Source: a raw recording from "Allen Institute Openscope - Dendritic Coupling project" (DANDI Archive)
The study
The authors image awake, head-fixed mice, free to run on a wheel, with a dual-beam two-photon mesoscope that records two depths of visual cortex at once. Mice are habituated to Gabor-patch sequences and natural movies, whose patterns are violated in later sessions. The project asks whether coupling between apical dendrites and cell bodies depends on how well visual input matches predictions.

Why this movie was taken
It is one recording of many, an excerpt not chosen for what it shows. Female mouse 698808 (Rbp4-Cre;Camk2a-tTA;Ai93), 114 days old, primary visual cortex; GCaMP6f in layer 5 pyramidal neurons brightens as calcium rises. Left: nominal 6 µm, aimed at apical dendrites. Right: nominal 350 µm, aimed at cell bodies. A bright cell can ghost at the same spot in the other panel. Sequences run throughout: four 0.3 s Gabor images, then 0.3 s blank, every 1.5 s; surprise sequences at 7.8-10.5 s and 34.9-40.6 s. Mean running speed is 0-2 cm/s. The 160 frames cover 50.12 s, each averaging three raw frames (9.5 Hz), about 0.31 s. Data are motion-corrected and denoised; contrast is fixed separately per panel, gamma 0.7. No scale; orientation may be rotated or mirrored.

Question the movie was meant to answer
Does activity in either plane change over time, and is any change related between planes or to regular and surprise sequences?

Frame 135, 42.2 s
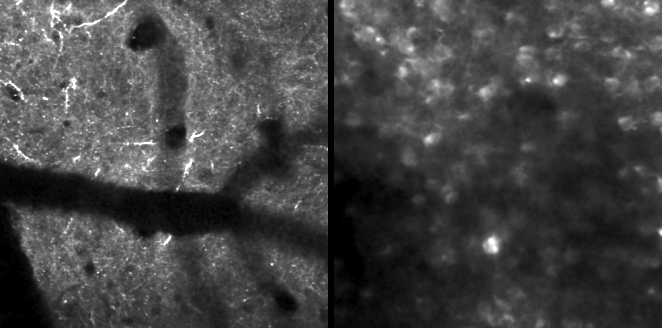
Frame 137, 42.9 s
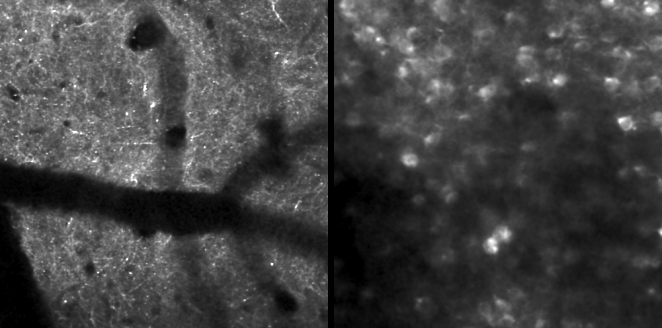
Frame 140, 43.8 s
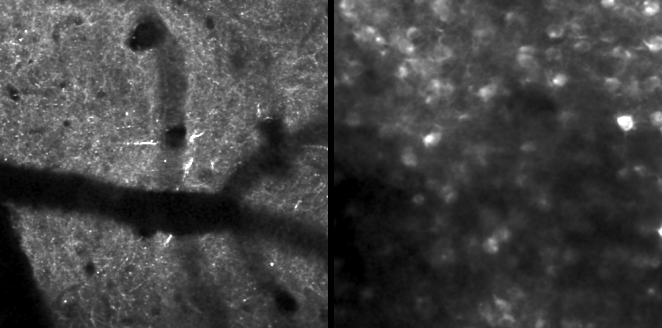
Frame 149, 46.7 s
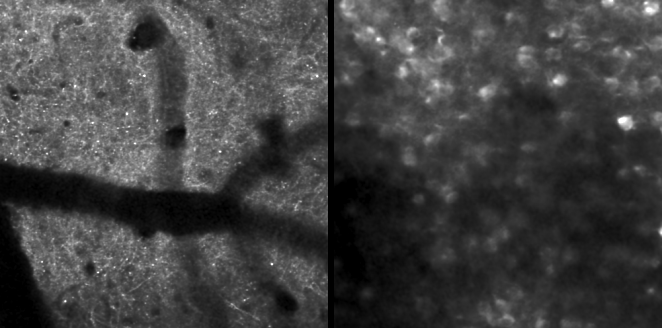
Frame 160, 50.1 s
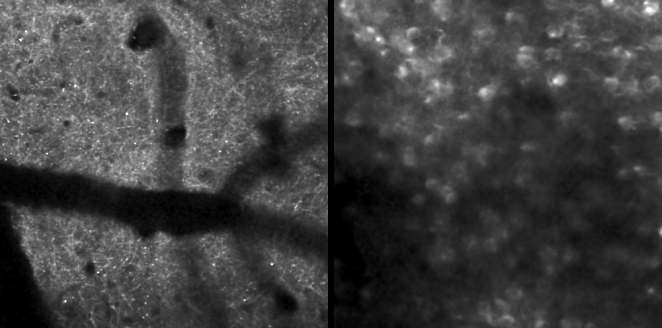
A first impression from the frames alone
Edge profile fires late in five successive sequences while its apparent tuft drops out after the third. Frames: the profile rises near 42.2, 43.8, 45.1, 46.9 and 48.2 s. The same branches light with the first three but not the last two. Inference: on the extrapolated clock all five fall about 1.2-1.5 s after sequence start, around the end of the fourth image and the blank. This suggests a late-image, offset or anticipatory response switched on for a run of sequences, starting soon after regular sequences returned. The loss of branches while the deep signal continues could mean tuft invasion adapts, bursts shrink, or the branches belong to another cell. An intrinsic rhythm near 1.5 s is also possible. The profile did not respond to most earlier sequences.

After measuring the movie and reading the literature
Cell keeps firing while matched dendrites go quiet
At the end of one clip a deep brain cell at the picture's edge lit up five times at about 1.5-second intervals, the pace of the images the mouse was watching, while surface branches that may or may not belong to it lit up fully with the first two, partly with the third and not with the last two.

Said first: nothing here shows that the deep profile and the branches are one neuron, and the only isolated large event of the profile left the branches nearly dark. The claim is about one profile in one movie.

What is seen. A profile at the right edge, quiet from 28 s, rises five times from 42.3 to 48.4 s; unclipped pixels show the same peaks. Branches round the side vessel brighten with three of its six large events. At the third run event four of six measured branches respond at 0.26-0.71 of their first response and two at 0.03-0.04; none responds to the fourth or fifth. The branches never rise without the profile. Motion, repeated frames and focus do not explain the loss.

Timing. All six large events fall near one phase of the 1.5 s sequence; local jitter gives p 0.0004, about 0.006 after correction for 16 cells. Locked cells number 41 of 108 in five Gabor movies and 0 of 17 in natural movies, and trial periods away from 1.5 s give few. So the cell is probably visually driven. A run of this length is less secure: p 0.078 for this cell when bursts are kept. Pooled activity in this movie has no common phase. At 0.31 s per frame and on an extrapolated clock, "offset" and "anticipatory" are untested. A sequence feature such as orientation could explain why most sequences failed; earlier work drew orientation at random per sequence. That is inference.

Drop-out. The profile is the best of 83 deep regions for the four main branches, narrowly after correction (p 0.041), but the tip and right-edge branches prefer another region, not significantly. The third and fifth events are of similar summed size with different branch outcomes, and the isolated event is as large as either. Size alone and adaptation alone therefore both fit badly; a second cell, or variable invasion, fits better. A five-event run in 798 shows no decline, though its branch pairing is weak. The same cell is out of view in the mouse's other sessions.

Literature. About 40% of somatic transients in such cells fade before the tuft (PMC6974354), and spikes can fail at branch points (PMC13050696). What is left is one possible ordered example across stimulus-paced events. The record reports no result, and no paper for this dataset was found.

Averaging and denoising could hide weak branch responses, not ones as large as the first two; the excerpt stops mid-run. Deciding test: across the full session, ask whether the branches ever fire without the profile, and relate branch response to event size, place in run and orientation.

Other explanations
Different or several cells, about 55%: For: dense labelling, parents outside the field, 24.35 s event, many tufts active near 42.2 s (1,501 left pixels rising by more than 40 at frame 135 against 246 at 140), separate tip/right group. Against: three shared events and no better in-field soma for the four main branches.
Within the one-cell half:
- Weak or slow spiking not reaching the tuft, about 30%. For: lower peak increments at events 4-5 (about 32 and 29, against 40 and 59) and at 3 (33); published asymmetric coupling. Against: event 3 against events 4-5 differ little in peak (33 against 32 and 29) but fully in branch response; isolated event peak about 50 with nearly dark branches.
- Adaptation through the run or with returning regular sequences, about 8%. For: ordered decline. Against: the isolated 24.35 s event, no run before it; no decline in 798 (branch steps 2.2, 6.2, 0.8, 4.7-9.0, 18.7), where pairing is weak.
Intrinsic 1.5 s rhythm, about 8%. For: one run. Against: period scan and natural-movie control, isolated event at the same phase. No useful grey-screen test: 9.9 s in 745 with running.
Artefact, about 3%: For: the authors' denoising and the three-frame average could alter small events, and the profile is cut off. Against: motion, repeats, focus and saturation checks; crosstalk ghost sits at its own position, weakly.

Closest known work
Nearest opened: PMC6974354 (Francioni 2019, passages). Same: layer 5, primary visual cortex, awake mice, soma and tuft calcium; about 40% of somatic transients attenuate with distance and small size before the tuft; nearly all tuft events are in the soma. Differs: identified, sparsely labelled neurons; passages read do not analyse order in a run; coupling there did not change with visual stimulation.
PMC13050696 (review, passages): later spikes in a train fail at successive branch points, more in distal branches. Differs: within spike trains, not events 1.5 s apart.
PMC10860604 (passages): similar Gabor sequences, mean orientation random per sequence; no same-cell coupling.
PMC10192216, PMC12094227, PMC11787536: abstracts only, not opened.
Left as new: one unproven soma-branch pairing with an ordered loss over five stimulus-paced events, not found in the passages and abstracts read.

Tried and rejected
Saturation, motion, repeated frames, focus change, edge or crosstalk artefact as the cause of the peaks or the loss. Common population phase in this movie (none). The earlier uniform-placement p 0.03 for the run is superseded by the burst-preserving jitter, p 0.078-0.109. Following the cell in 745 and 809 (field shifts about 8-9 px, registration correlation about 0.72). A small branch bump at 24.3 s: template 0.049 against quiet values up to 0.062, so not counted. Drop-out in other runs: 0 of 2.
Could processing have made it? The projection cannot link a soma to its tuft, and adds out-of-plane signal. Three-frame averaging blurs phase to about 0.3 s and could shrink brief branch events, but cannot remove responses as large as those at events 1-2. Denoising by the authors could suppress weak ones; raw data were not available. The 50 s excerpt ends during the run, so its length and recurrence are unknown.
Not run: coupling against surprise (one run, beginning about 1.7 s after the second surprise block), orientation, full-session phase.

